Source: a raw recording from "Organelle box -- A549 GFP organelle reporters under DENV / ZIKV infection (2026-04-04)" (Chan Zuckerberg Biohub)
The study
A live-imaging collection of human lung adenocarcinoma A549 cells. Each well carries one GFP-tagged organelle marker and is uninfected, Dengue-virus-infected or Zika-virus-infected, so that organelles and cell form can be compared across conditions over time. For LAMP1 there is one well per condition.

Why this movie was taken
It is one of 8 Dengue fields with this marker, all from well A2; fields may overlap and are not independent replicates. Nobody chose it for what it shows, so it may be uneventful. Left: GFP-tagged LAMP1, a marker for lysosomes, as a maximum projection that may not span the cells' whole depth, shown reduced in size with gamma 0.7 and fixed contrast; the brightest parts can saturate. Right: one plane of label-free phase reconstructed from brightfield. Spinning-disk confocal, 0.352 µm per pixel. There are only 5 frames, at 0, 6, 12, 18 and 24 h after the first; filming began a few hours after virus was added, and the dose is not given. No channel reports which cells are infected. Cells can move, divide or detach unseen between frames. Bleaching, drift and focus are uncorrected.

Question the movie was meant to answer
In a well given Dengue virus, do the LAMP1 signal (brightness, distribution) and the cells' number, shape and texture change over 24 h, and if so, how and in which cells?

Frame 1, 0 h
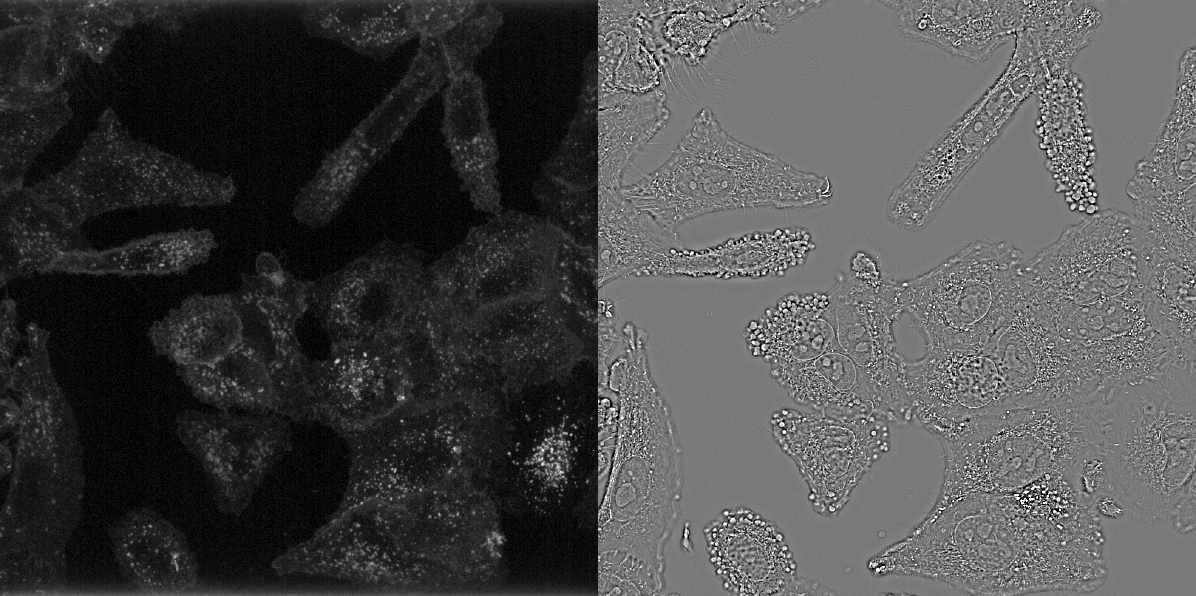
These A549 lung epithelial cells carry GFP on LAMP1, a heavily glycosylated protein of the late endosome and lysosome membrane. Lysosomes receive cargo from endocytosis and autophagy, digest it in acid, and move along microtubules between the cell centre and edge. In other work, dengue virus enters by endocytosis, uses endosomal acid to fuse, and then replicates on remodelled ER, so infection could alter lysosome number, position or LAMP1 level. The movie asks whether that happens here over 24 h.

A few hours after virus was added, most cells are spread and attached, some in a patch with touching borders, others alone in open space. Their LAMP1 sits in many separate puncta around dark nuclei and out into the cytoplasm, with a faint haze and cell outline that probably reflect LAMP1 passing through the secretory route and plasma membrane. Lysosomal signal differs between neighbours: one flat cell at the patch edge holds a dense, bright cluster with little haze, while others are dim, perhaps from uneven expression or lysosome load. Several cells, both elongated and compact, are studded with rounded surface protrusions, probably blebs. Stress, motility or early infection could cause these, and nothing here identifies infected cells.

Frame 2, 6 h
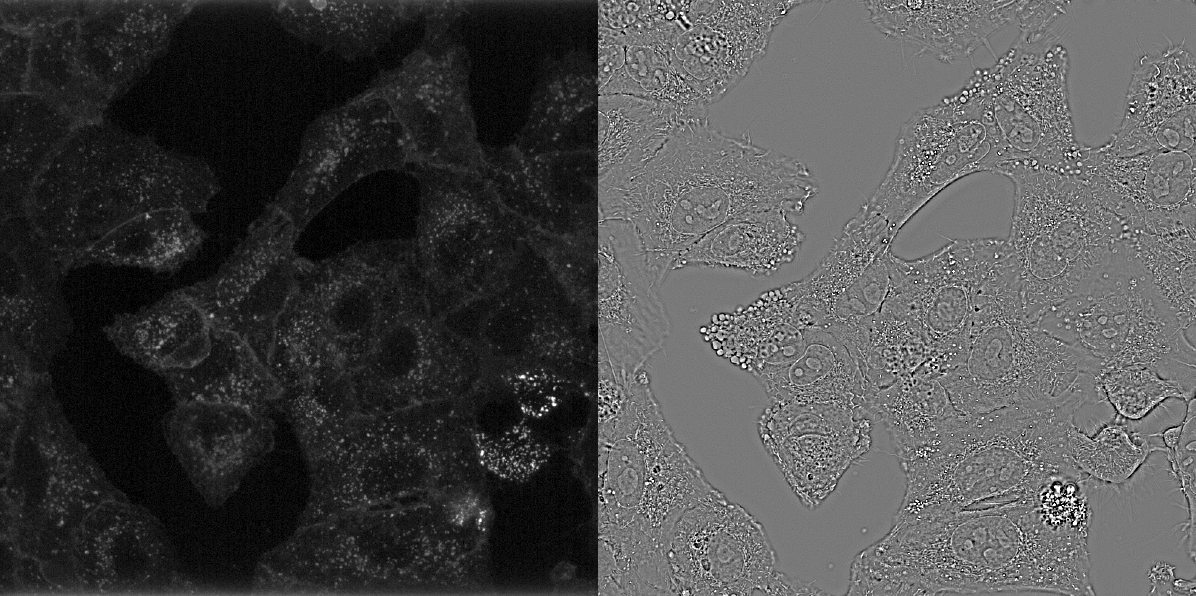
The A549 cells are mostly still spreading, moving and probably dividing, with cell cover rising from about 66% to 77% of the field and no uniform lysosomal response. The flat, LAMP1-rich cell at the patch edge has given way to two compact cells, each packed with bright puncta and little haze, with thin fibres trailing from their edges. Division is the leading explanation, since daughters would share the parent's unusual labelling. Each compact cell nevertheless carries well over half of the parent's punctate signal, so a simple split is not shown, though overlap in the parent's dense cluster makes this loose. Retraction of the parent beside a newcomer remains possible.

Elsewhere, formerly separate elongated cells have broadened and joined neighbours, enclosing a gap, and several have lost much of their blebbing. That favours recovery of attachment over progressive damage, though one edge cell still blebs heavily. A cluster of large puncta over coarse granules in one central cell is now finer, more scattered and about half as bright. The isolated wedge-shaped cell has more LAMP1 haze and fainter puncta. Beside the lower cells, a coarse, dark-grained body has become compact and coincides with bright LAMP1, possibly a dying cell. None of this identifies infection.

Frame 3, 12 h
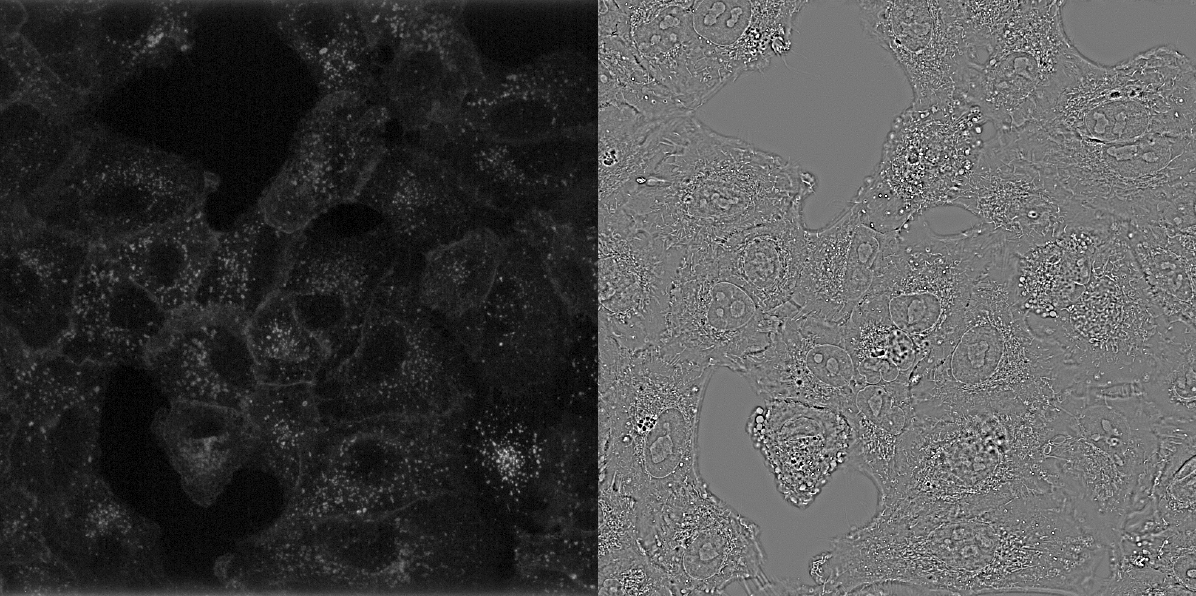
The A549 cells keep spreading into free space and closing up as a sheet, now covering about 88% of the field. Cells bridge the open channel, and the enclosed gap has shrunk to a slit, so adhesion and motility still work across most of the field. Blebbing is shifting between cells: the heavily blebbed edge cell is no longer recognisable among flat neighbours, while others now bleb. The isolated wedge-shaped cell instead stays put and becomes more granular and blebbed. Its LAMP1 is shifting from puncta toward haze: the puncta have weakened since 0 h while the haze has risen and is densest beside the nucleus. A larger secretory-pathway pool or a thicker cell body could do this, and stress or infection could lie behind it.

Lysosomes stay punctate in most cells, with no shared brightening. The central cell has gathered its lysosomes beside its nucleus again, over the coarse granules it has carried since 0 h, and a lower neighbour now shows coarse granules too. The two compact LAMP1-rich cells have given way to one flat area with a single radiating cluster, so the division reading is less secure; one may have left or dimmed. The coarse body is gone, presumably detached or cleared.

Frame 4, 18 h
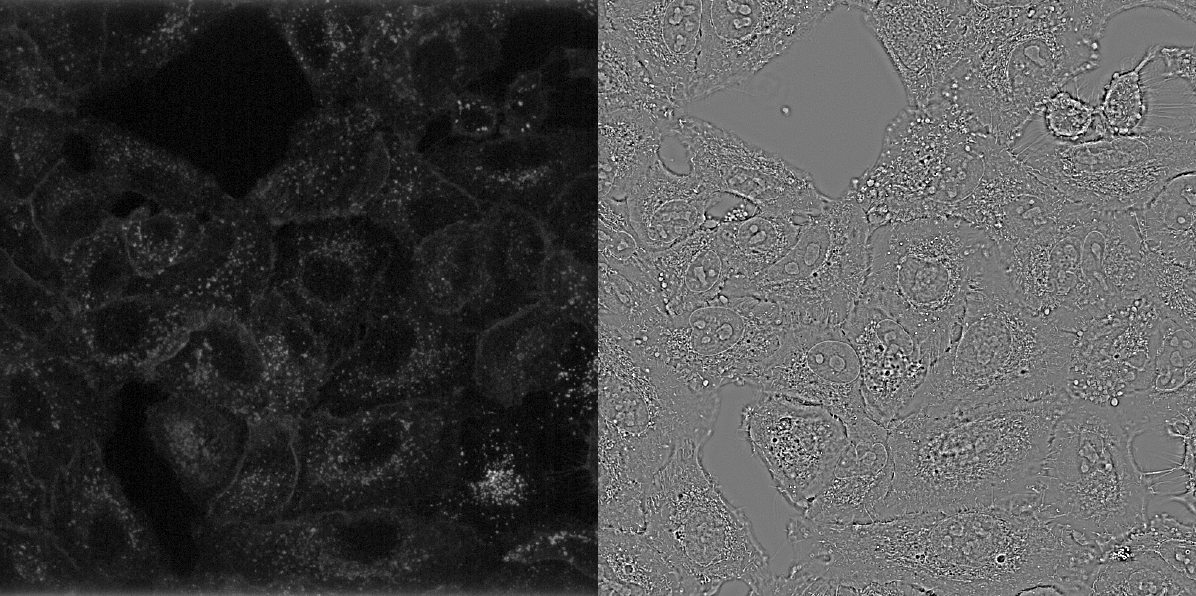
The A549 sheet is still rearranging, and one spread cell has probably divided. At its margin, two small, rounded cells with thin retraction fibres now lie beside widened open space, where one of two broad cells was spread at 12 h; the other is still there. The paired, compact form suggests recent daughters, with their lysosomes crowded into a few bright puncta, but mitosis was not caught and two retracting cells remain possible.

Elsewhere, neighbours have closed the slit and narrowed the lower channel, while two small gaps have opened among other cells. A cell now abuts the formerly isolated wedge-shaped cell, which has lost most of its edge blebs, though its granules and LAMP1 haze persist; this argues against steady decline. The blebbed patch right of centre has also flattened, while a cell below it now blebs, so blebbing looks reversible.

The LAMP1-rich cell keeps its cluster beside the nucleus, with half the punctate signal still within about 5.5 µm of its centre, so its lysosomes hold their inward position. The central granular cell's cluster has loosened slightly without clear dimming. Bright puncta with little haze have also appeared at the field edge, part of a second LAMP1-rich cell. None of this is a shared lysosomal response attributable to dengue.

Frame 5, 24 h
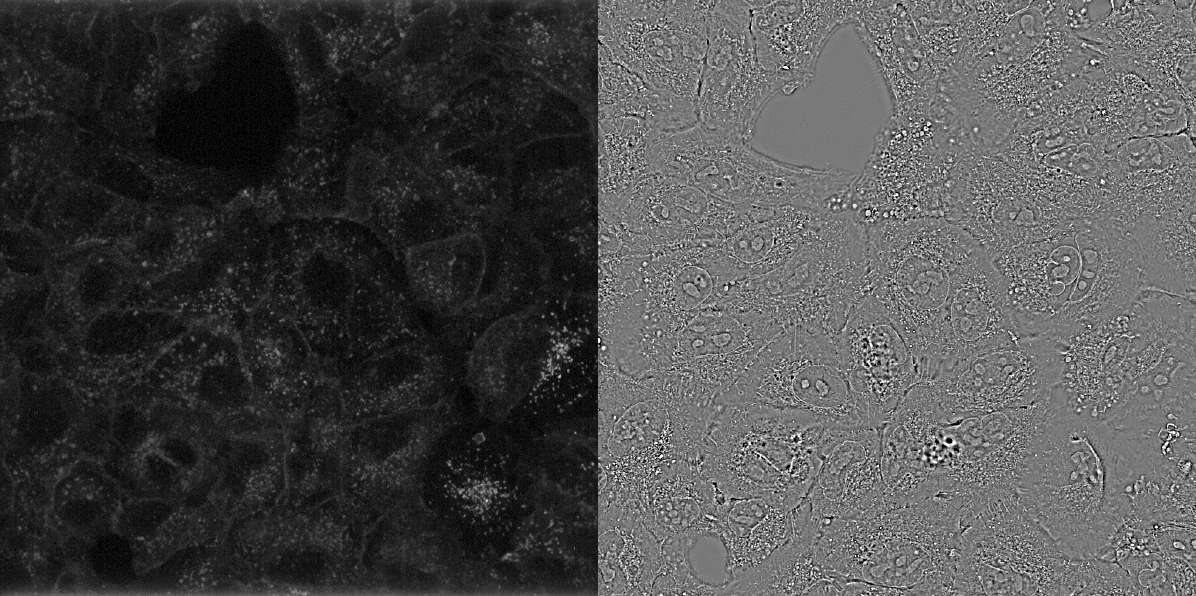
The A549 cells have nearly completed their sheet, covering about 97% of the field. They have narrowed the upper opening and reduced the lower channel to a small hole, while spread cells now fill the space around the rounded pair. That pair is no longer distinguishable, as expected if they were daughters that respread, though retracted cells could also re-flatten. The wedge-shaped cell has been taken into the sheet, its edge blebs gone, but it keeps its granular texture and shows LAMP1 haze and a streak beside its nucleus. Adhesion and motility clearly persist, with no widespread cell loss.

The LAMP1-rich cell's cluster remains beside its nucleus with little change in spread. The second bright, low-haze cell, at the field edge at 18 h, has moved further in. It could be the missing sister, but cannot be traced.

The central granular cell keeps its coarse bodies, and those of the lower neighbour have become denser. No matching bright LAMP1 appears there, so these may be lipid droplets or vacuoles. Blebs persist beside the upper gap. The brightest puncta are about a quarter dimmer than at 0 h outside the LAMP1-rich cells, but uninfected fields dim at least as much, so bleaching or a culture effect is likelier than infection. Without an infection marker, dengue can be neither credited nor excluded.

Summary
LAMP1 marks lysosomes and late endosomes, which receive endocytic and autophagic cargo, digest it and move along microtubules. At 0 h the A549 cells are partly scattered, with LAMP1 puncta around the nucleus and through the cytoplasm. By 6 h elongated cells have broadened and joined neighbours. Cells then bridge the open channel (12 h) and close the inner slit (18 h), leaving two main openings in a nearly complete sheet at 24 h. Spreading, migration and probably division drive this, though mitosis was never caught. Two compact cells at 6 h and a rounded pair at 18 h may be daughters; the second case is the stronger.

Lysosomes stay punctate in most cells and rearrange cell by cell. The LAMP1-rich cell has a radiating cluster by 12 h and holds it to 24 h. A central cell's lysosomes scatter by 6 h, gather by 12 h and then loosen slightly. A wedge-shaped cell shifts from puncta toward haze by 12 h. Blebbing also comes and goes. A compact, coarse body present at 6 h has gone by 12 h, perhaps a dying cell that detached.

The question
The movie answers partly: it shows change, but not whether dengue caused it. Cell cover rises from about 66% to 97% between 0 and 24 h, and cells shift from elongated or isolated to broad and touching. Three uninfected fields from the same set close in the same way (about 64–68% to 95–96%), so infection did not visibly stop spreading here. Exact counts are uncertain because cells enter and leave. Texture changes locally: blebs shift at 6, 12 and 18 h, one central cell is coarsely granular from 0 h, and a neighbour becomes so at 12 h and more at 24 h. Blebbed cells, coarsely granular cells and compact pairs also occur in the uninfected fields.

LAMP1 distribution changes in individual cells without a shared shift, and no common brightening appears. The brightest puncta outside the LAMP1-rich cells dim by about a quarter over 24 h. Uninfected fields fall by about 28–36%, and puncta stay as sharp, so bleaching or a culture effect is likelier than focus or dengue; a denser dengue field in this well barely dims. With infected cells unmarked and one well per condition, responders cannot be assigned and a dengue effect in a few cells cannot be excluded.

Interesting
1. A few cells carry very bright puncta with almost no haze (0 to 24 h, with a second one entering by 18 h). They may make little new LAMP1 but retain it in lysosomes, or contain autofluorescent material. The pattern is clear; the cause is a guess. LAMP1 antibody, unlabelled control cells and lineage tracking would separate these.

2. The wedge-shaped cell loses punctate contrast as its haze rises (0 to 12 h), blebs more at 12 h, then loses its blebs (18 h) and enters the sheet (24 h). Its LAMP1 may be held in the secretory route, or the cell may simply be thicker. I am confident of the shift, not its cause. Its loss of blebs, with that of an elongated cell between 0 and 12 h, shows that blebbing can reverse. A Golgi marker, cell-height imaging and dengue antigen staining would test this.

3. Coarse bodies persist in a central cell from 0 h and appear in a lower neighbour at 12 h, densest at 24 h without matching bright LAMP1. They could be vacuoles or lipid droplets. In other work dengue capsid collects on lipid droplets [PMC2760139], while dengue-induced autophagy depletes them in liver-derived cells [PMC3185800], so a build-up does not by itself point to infection. Confidence in their identity is low. Neutral-lipid dye with dsRNA or NS3 staining, in infected and uninfected wells, would test this.

